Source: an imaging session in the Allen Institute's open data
# Inhibitory neurons that prefer faint patterns, and a few that answer fast motion a second late

Inhibition in the cortex is usually pictured as growing with the input it has to restrain. In the upper layers of this mouse's primary visual cortex, most inhibitory neurons did the reverse. Four in five were more active for a barely visible grating than for a bold one. Most of these stayed active in front of a blank grey screen, and they were quietest when a bold pattern moved quickly.

Within this broad suppression, 17 cells did something else. When a fast grating appeared while the mouse was running, they waited for about a second and then climbed until the grating ended. Most lay in one band of depth, and those cells fluctuated together even during other gratings.

## The circuit and the experiment

Cortical inhibitory neurons, or interneurons, fall into a few families. Parvalbumin (PV) cells inhibit the cell bodies of excitatory neurons, and somatostatin (SST) cells inhibit their dendrites. VIP cells mainly inhibit SST cells, which inhibit them in return. Neurogliaform cells, common in layer 1, spread a slower inhibition. Earlier work found that VIP cells favour low contrast and SST cells high contrast (Millman et al., 2020, eLife).

Here the calcium indicator jGCaMP8s was targeted to all inhibitory families at once, in a five-month-old male mouse. The recording followed 533 cells in a column 400 µm wide, at eight depths from 36 to 311 µm, roughly layers 1 to 3. No cell's family is known, so every assignment below is a guess.

The mouse belonged to a learning study, but in this hour it had no task. It watched 1,094 drifting gratings, each shown for 2 s in one of eight directions and followed by 1 s of grey. Two blocks varied contrast from 5% to 80% at a drift rate of 1 cycle per second (1 Hz). Two varied the rate from 1 to 15 Hz at 80% contrast. Six minutes of grey divided the session. The mouse ran on 56% of trials, typically at 44 cm/s. The gratings appeared 20 s later than their stored times, and their labels were inferred and checked against the responses.

Activity is given as a percentage above each cell's baseline fluorescence (ΔF/F), and changes in it as points. Unless stated otherwise, a response is the change from just before a grating to its last 1.5 s.

## Four in five interneurons prefer faint gratings

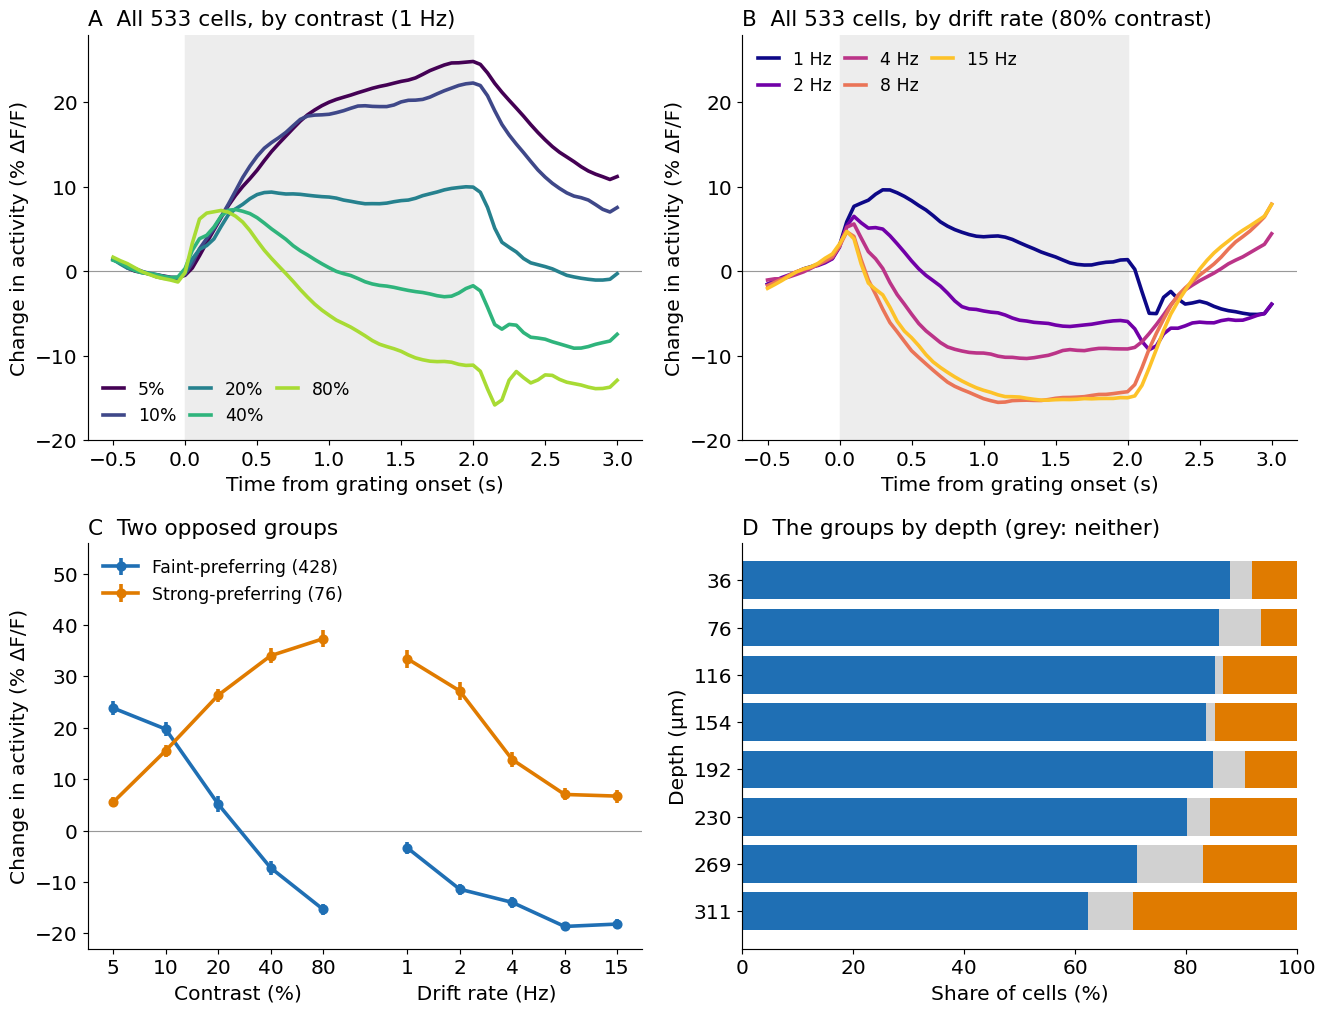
The average cell rose by 21 points at 5% contrast, rose by 9 at 20%, and fell by 6 at 80% (panel A). Activity rose in 92% of the cells during the faintest grating and fell in 65% during the boldest. The average rise and fall both held against the few trials in which the screen stayed blank.

In all, 428 cells (80%) were reliably more active at 5–10% contrast than at 40–80%. I call them faint-preferring. Another 76 (14%), the strong-preferring cells, did the opposite (panel C). Shuffled trials typically yielded no cell of either kind. Strong-preferring cells grew commoner with depth, from 7% in the top two planes to 30% in the deepest (panel D).

All 395 cells that preferred faint gratings in the first contrast block leaned the same way half an hour later. Bold gratings tended to slow the mouse, but that does not explain the preference: 396 cells showed it on running trials alone and 437 on still trials alone. The neuropil, the mesh of fibres around the cells, also preferred faint gratings, yet 405 cells kept the preference when its signal was subtracted in full. The minority is less secure in number, since only 38 cells qualified with no subtraction at all.

The two groups resemble VIP and SST cells, but VIP cells are far too few to make up 80% of interneurons. Layer 1 neurogliaform cells are also reported to prefer low contrast (Huang et al., 2024, preprint). Even at 230 µm, however, 77 of 96 cells did so. Either many PV cells join in, or they are under-represented among the cells that could be seen.

VIP cells are reported to favour faint patterns moving from front to back. This mixed group favoured an axis instead. It rose by 31 points for the presumed front-to-back direction and 27 for its opposite, an unreliable difference, but by only 19 for the other six directions. The advantage of that axis appeared in both contrast blocks.

A plausible cause of the preference for faint gratings is that a large, bold grating recruits enough suppression to lower local excitatory firing, so that most interneurons lose their drive. Mouse visual cortex is known to depend on inhibition to stabilise its recurrent excitation, and in such networks inhibitory firing can move in paradoxical directions (Sanzeni et al., 2020, eLife). Excitatory cells were not recorded here, so this remains an interpretation.

## Fast motion turns down both groups

Speeding up a bold grating lowered activity further (panel B above). Mean activity was 50% above baseline during the faintest gratings, 29% during bold 1 Hz gratings and about 10% at 8 Hz. In all, 408 cells (77%) were less active at 8–15 Hz than at 1–2 Hz.

This argues against the simplest circuit, in which the strong-preferring cells alone silence the majority. Between 1 and 8 Hz the response of the strong-preferring cells shrank from 33 points to 7, which should have released the others. Instead the majority's suppression deepened from 3 points to 19. (The bold 1 Hz grating appears twice in panel C. It brought the majority to about the same level in both kinds of block, but from different starting levels.)

Fast gratings therefore probably act by another route. They may withdraw excitation from both groups, or recruit inhibitory cells below the imaged depth. They may also work through the few cells that fast motion does drive.

## Seventeen cells respond to fast motion a second late

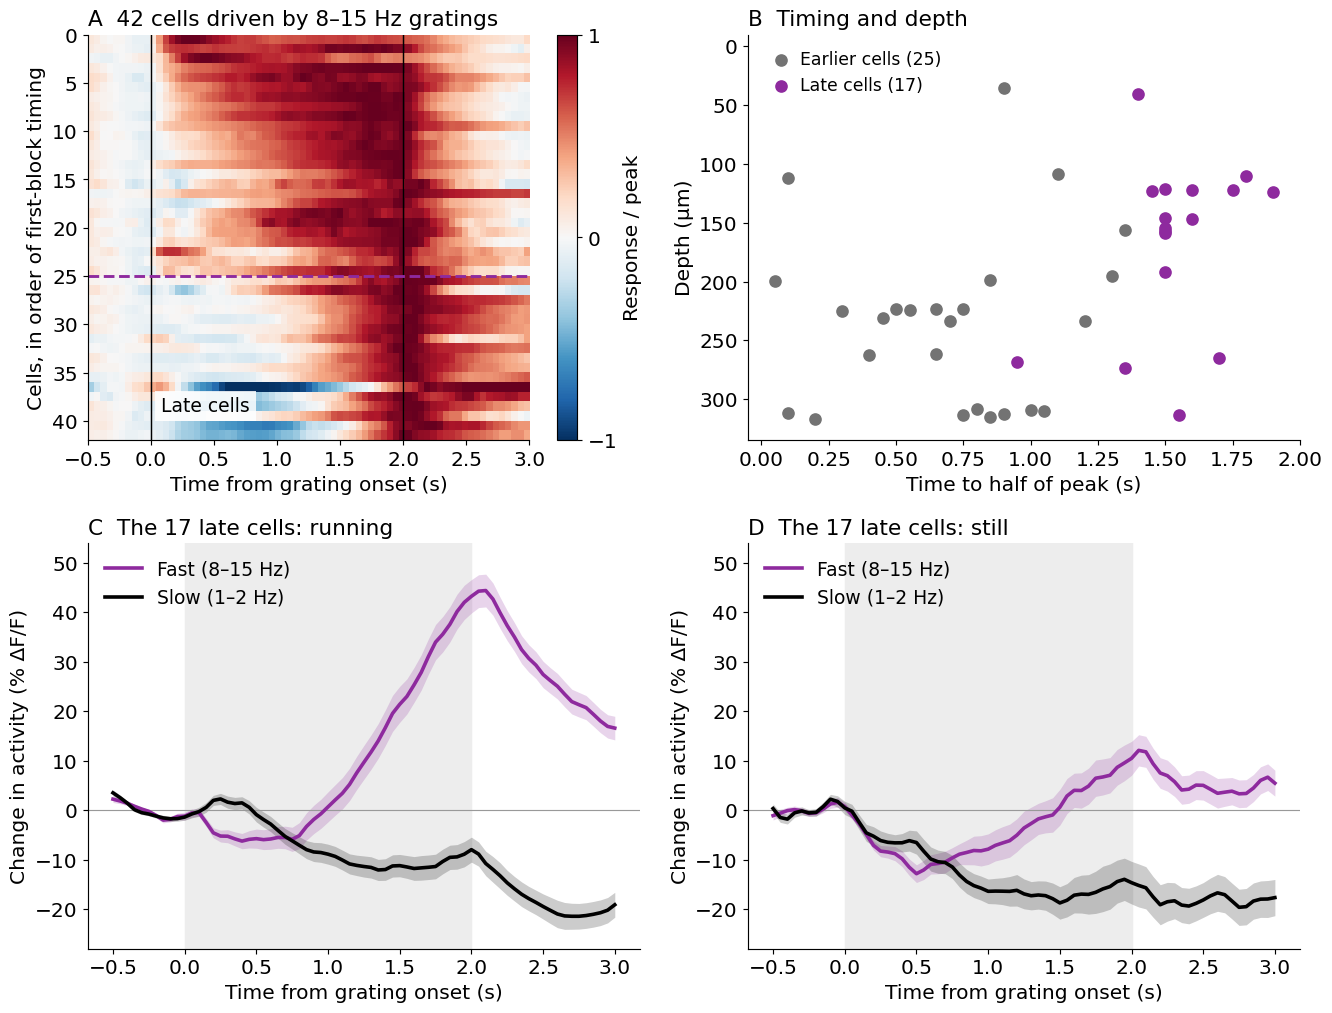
During running, 42 cells (8%) preferred 8–15 Hz gratings to slow ones and had risen by more than 20 points around the grating's end. They were picked from the first speed block. The figure shows the second, 34 minutes later, in which 38 of them qualified again.

Each of these cells rose with its own delay, and most then stayed up until the grating ended (panel A). Their times to half of peak ranged from under 0.1 s to 1.9 s, and the order was nearly identical in the two blocks (rank correlation 0.95). The 25 earlier cells reached half of peak at a median of 0.75 s. They were mostly deep, with 21 at 192 µm or below.

The other 17, the late cells, had taken more than 1.2 s in the first block, and took a median of 1.5 s in the second. This boundary cuts a continuum, but the late end has its own character. Twelve of the 17 lay at 116–192 µm, a band holding 35% of all cells (panel B). Fourteen were faint-preferring, so a bold grating would ordinarily have suppressed them.

From 0.2 to 0.8 s into a fast grating the late cells sat about 5 points below their starting level. Around its end they averaged 36 points above it, and they turned down as soon as it stopped (panel C). Bold, slow gratings left them 10 points down. The group rose by more than 20 points on 71% of fast running trials, against 9% of slow ones. Ten of the 17 favoured some directions over others, but the group as a whole had no detectable preference. When the mouse was still they climbed less than half as far, ending only 7 points above their starting level (panel D).

Fast motion was the best trigger for the late climb, but not the only one. Over the last second of a fast grating these cells gained 40 points. They also gained 10–12 points over the last second of slow gratings at 20–40% contrast, when the other faint-preferring cells were flat or falling.

Changes of pace did not cause the rise to fast gratings, which was 35 points on trials when the mouse never dropped below 30 cm/s. The surrounding neuropil dimmed by 4% while these cell bodies brightened by 16%. Many of the late cells were bright, and a heavy load of indicator can slow a cell's signal. Yet the same cells reached half of their response to faint gratings in 0.5 s.

Running is known to boost responses to high temporal frequencies in the visual thalamus (Aydın et al., 2018, Nature Communications), which could explain the dependence on state. It does not explain the delay. My guess is that these are a subtype of VIP cell, held down at first by inhibition that fades, or driven through synapses that strengthen during sustained input. A slow arousal signal triggered by the grating is another possibility. Since the cells were still climbing at 2 s, their full response is unknown.

## A bold grating excites before it suppresses, and ends with a dip

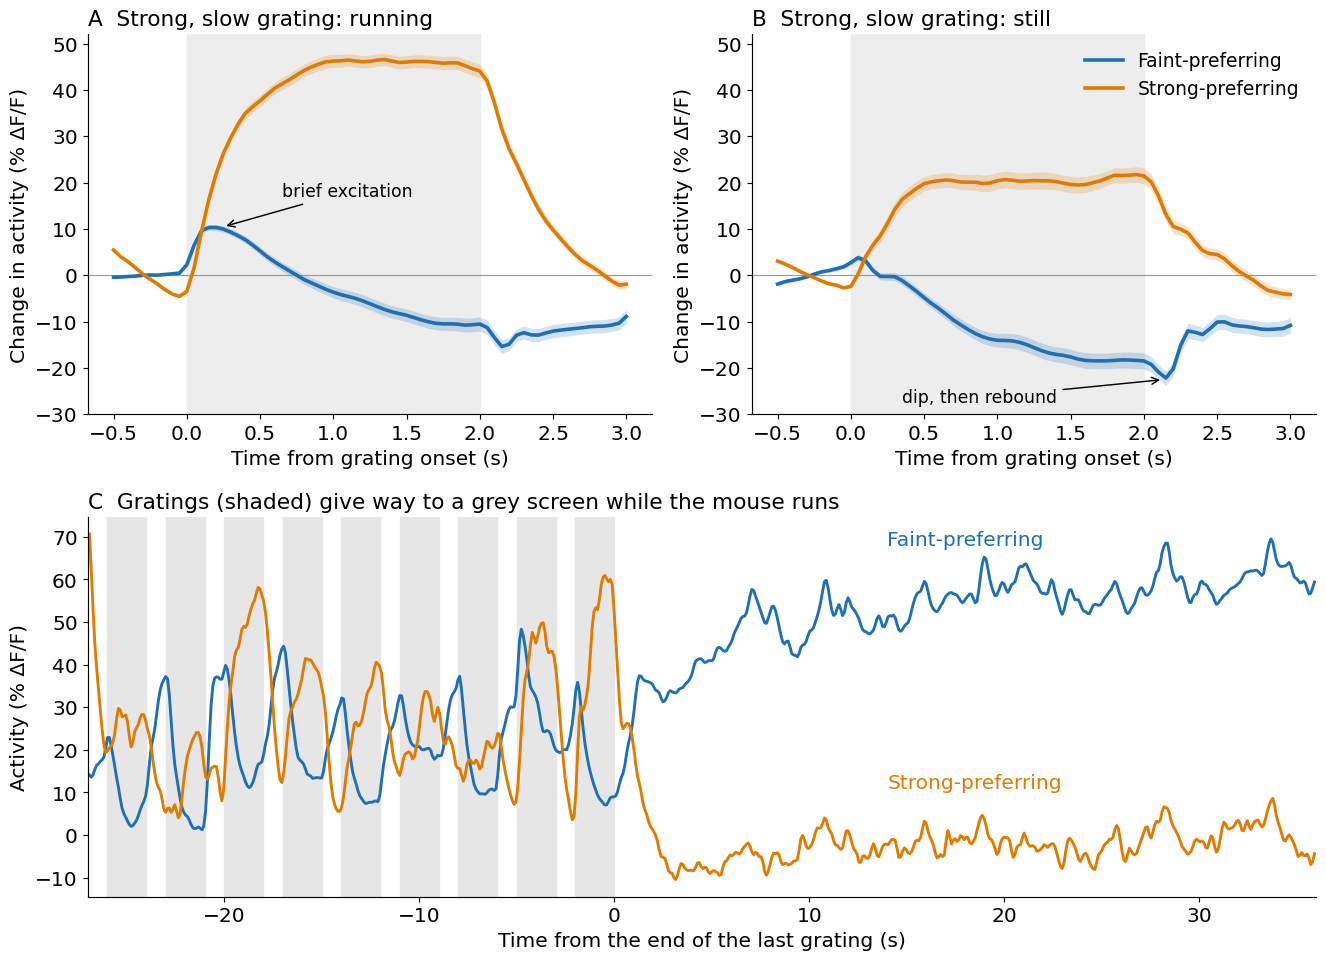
The faint-preferring majority does respond to bold gratings at first. During running, a bold, slow grating excited 79% of all cells within about 0.15 s. The faint-preferring cells peaked near 0.2 s and sank below their starting level by about 0.8 s (panel A). Their turn downward came as the strong-preferring cells were building, reaching half of peak at 0.25 s. In the still mouse the opening excitation was much smaller, 2 points against 9, and detectable in only 19% of cells (panel B).

This order suits a circuit in which incoming excitation reaches most cells and suppression develops within the cortex over the next few tenths of a second. For slow gratings, the timing fits a part for the strong-preferring cells.

Removing the grating did not simply release the suppressed cells. Within 0.1–0.2 s, 78% of all cells dipped, the faint-preferring ones by 4–5 points. By 0.3 s these had rebounded, by 11 points in the still mouse and 3 in the running mouse. The neuropil shared both brief events; with its signal subtracted in full, 67% of cells kept the opening excitation and 53% the dip. Fast gratings ended without a dip, and the majority climbed 26 points within the next second.

A slow grating may leave the retina and thalamus adapted to its last position, so that the return to grey acts as a new stimulus. A fast grating would leave no such trace. This is a guess, but it would explain why only slower gratings end with a jolt.

## On a grey screen, the majority stays on

When the gratings gave way to six minutes of grey, the two groups parted (panel C above). The mouse ran at nearly the same speed before and after, 54 and 58 cm/s. The strong-preferring cells fell from 27% above baseline to about zero within a few seconds. The faint-preferring cells rose from 20% to 36% within 2 s, then crept up to 57% over half a minute. This transition occurred only once, although the early rise also appeared on blank trials within the speed blocks.

Over the whole grey period, during running, the faint-preferring cells averaged 54% above baseline. That is close to their 60% during faint gratings, and far above their 27% during bold slow gratings and 13% during fast ones. As a group, these cells are therefore active by default, lifted a little by weak patterns and pushed far down by strong ones. Not every member fits. Seven in ten were more active on grey than during bold slow gratings, but a fifth stayed less than 15% above baseline on grey.

One second of grey is too short for the group to recover, so the level between gratings is itself a suppressed one. The slow climb may reflect recovery from adaptation somewhere in the pathway that drives them.

## Running nearly doubles the contrast needed to suppress the majority

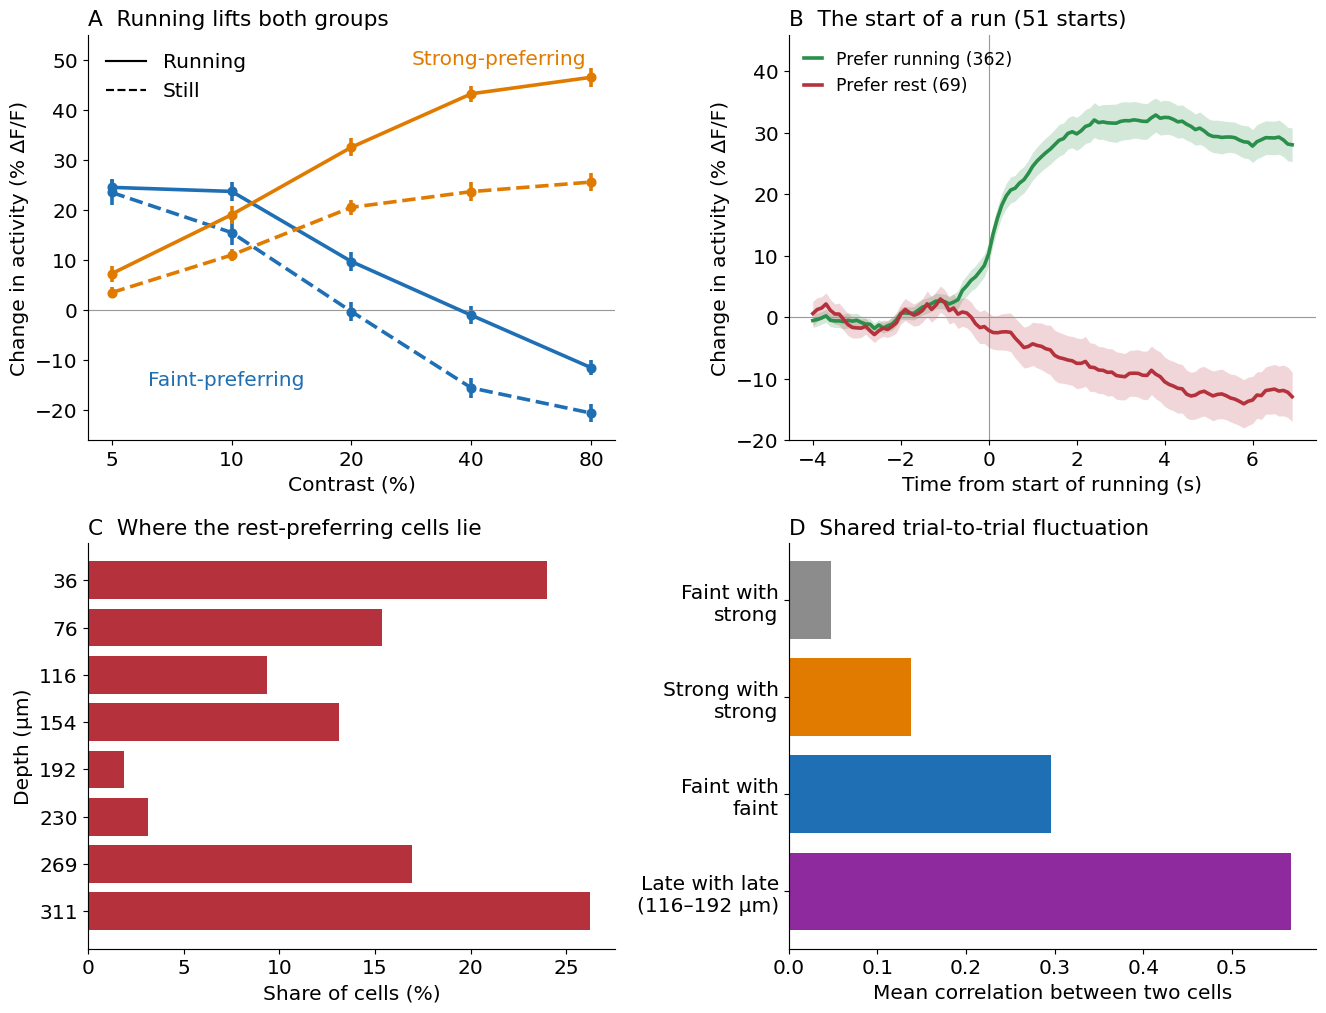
With the stimulus held constant, 362 cells (68%) were more active during running and 69 (13%) were more active at rest. These effects were stable between the two halves of the session (correlation across cells 0.95).

Running shifted the point at which gratings began to push the majority below its level between gratings. That point lay at 20% contrast in the still mouse (95% interval 17–23%) and at 37% in the running mouse (32–46%; panel A). Running also raised the response of strong-preferring cells to the boldest grating, from 26 points to 46, while leaving them quiet on grey. It thus amplified their visual response without driving them by itself.

Both opposed groups gained at once, which a pure seesaw between VIP and SST cells would not produce. Earlier work likewise found that running enhances SST responses to large stimuli (Dipoppa et al., 2018, Neuron). Added excitation or neuromodulation reaching both groups is the likelier cause.

When a run began, the running-preferring cells completed half their rise within 0.2 s, whereas the rest-preferring cells sank over several seconds, reaching halfway at very roughly 1.6 s (panel B). A simple shift of focus should have moved both together, although brain movement was not measured.

Rest-preferring cells made up 19% of the top two planes and 22% of the bottom two, but only 3% at 192–230 µm (panel C). The lower band is the less secure. The neuropil brightens during running, and without subtracting it only 32 cells preferred rest: 12% of the top planes and 6% of the bottom ones. Certain neurogliaform, layer 1 VIP and PV basket subtypes are known to favour quiet states (Bugeon et al., 2022, Nature). The upper and lower bands may therefore be different cell types with the same habit.

## The majority shares its fluctuations, and one band of late cells shares more

Cells varied from trial to trial beyond what the grating and running predicted, and part of this variation was shared. In the contrast blocks, two faint-preferring cells correlated at 0.30 on average, two strong-preferring cells at 0.14, and a mixed pair at only 0.05 (panel D). Distance mattered little. Over the whole session, faint-preferring pairs in one plane correlated at 0.36 when less than 50 µm apart and 0.33 when more than 300 µm apart. This points to a widespread input, perhaps arousal that running speed does not capture.

If the minority controlled the majority from moment to moment, their fluctuations should be opposed during bold gratings. The two group averages were nearly unrelated (0.14), but the figure runs from about +0.4 with no neuropil subtracted to −0.4 with all of it subtracted. These fluctuations therefore neither show nor rule out mutual inhibition.

The 12 late cells at 116–192 µm correlated at 0.57, against 0.32 for cells of similar depth and brightness. This coupling appeared in the contrast blocks, which contained no fast gratings and played no part in selecting the cells. They were typically about 180 µm apart, too far to be sharing light. The coupling has limits: I singled out this depth band after seeing the data, one borderline cell can lower the figure to 0.48, and all 17 late cells together correlated at only 0.33. On the grey screen the 12 were no more coupled than other cells at their depth. That favours a common input engaged by visual stimulation over permanent coupling among them.

## What this column suggests

In this one mouse, the set of active interneurons changed as the stimulus changed. A large majority, with shared fluctuations, was active for faint scenes and mostly for blank ones too. A smaller and somewhat deeper group took over for bold, slow patterns, and fewer than one cell in ten rose strongly for fast ones in preference to slow. Because some interneurons inhibit other interneurons, and calcium is an indirect measure of firing, less activity here need not mean less inhibition of excitatory cells. The clearest prediction concerns the late cells: if they are a true subtype, they should share a molecular identity and appear at a similar depth in other running mice.

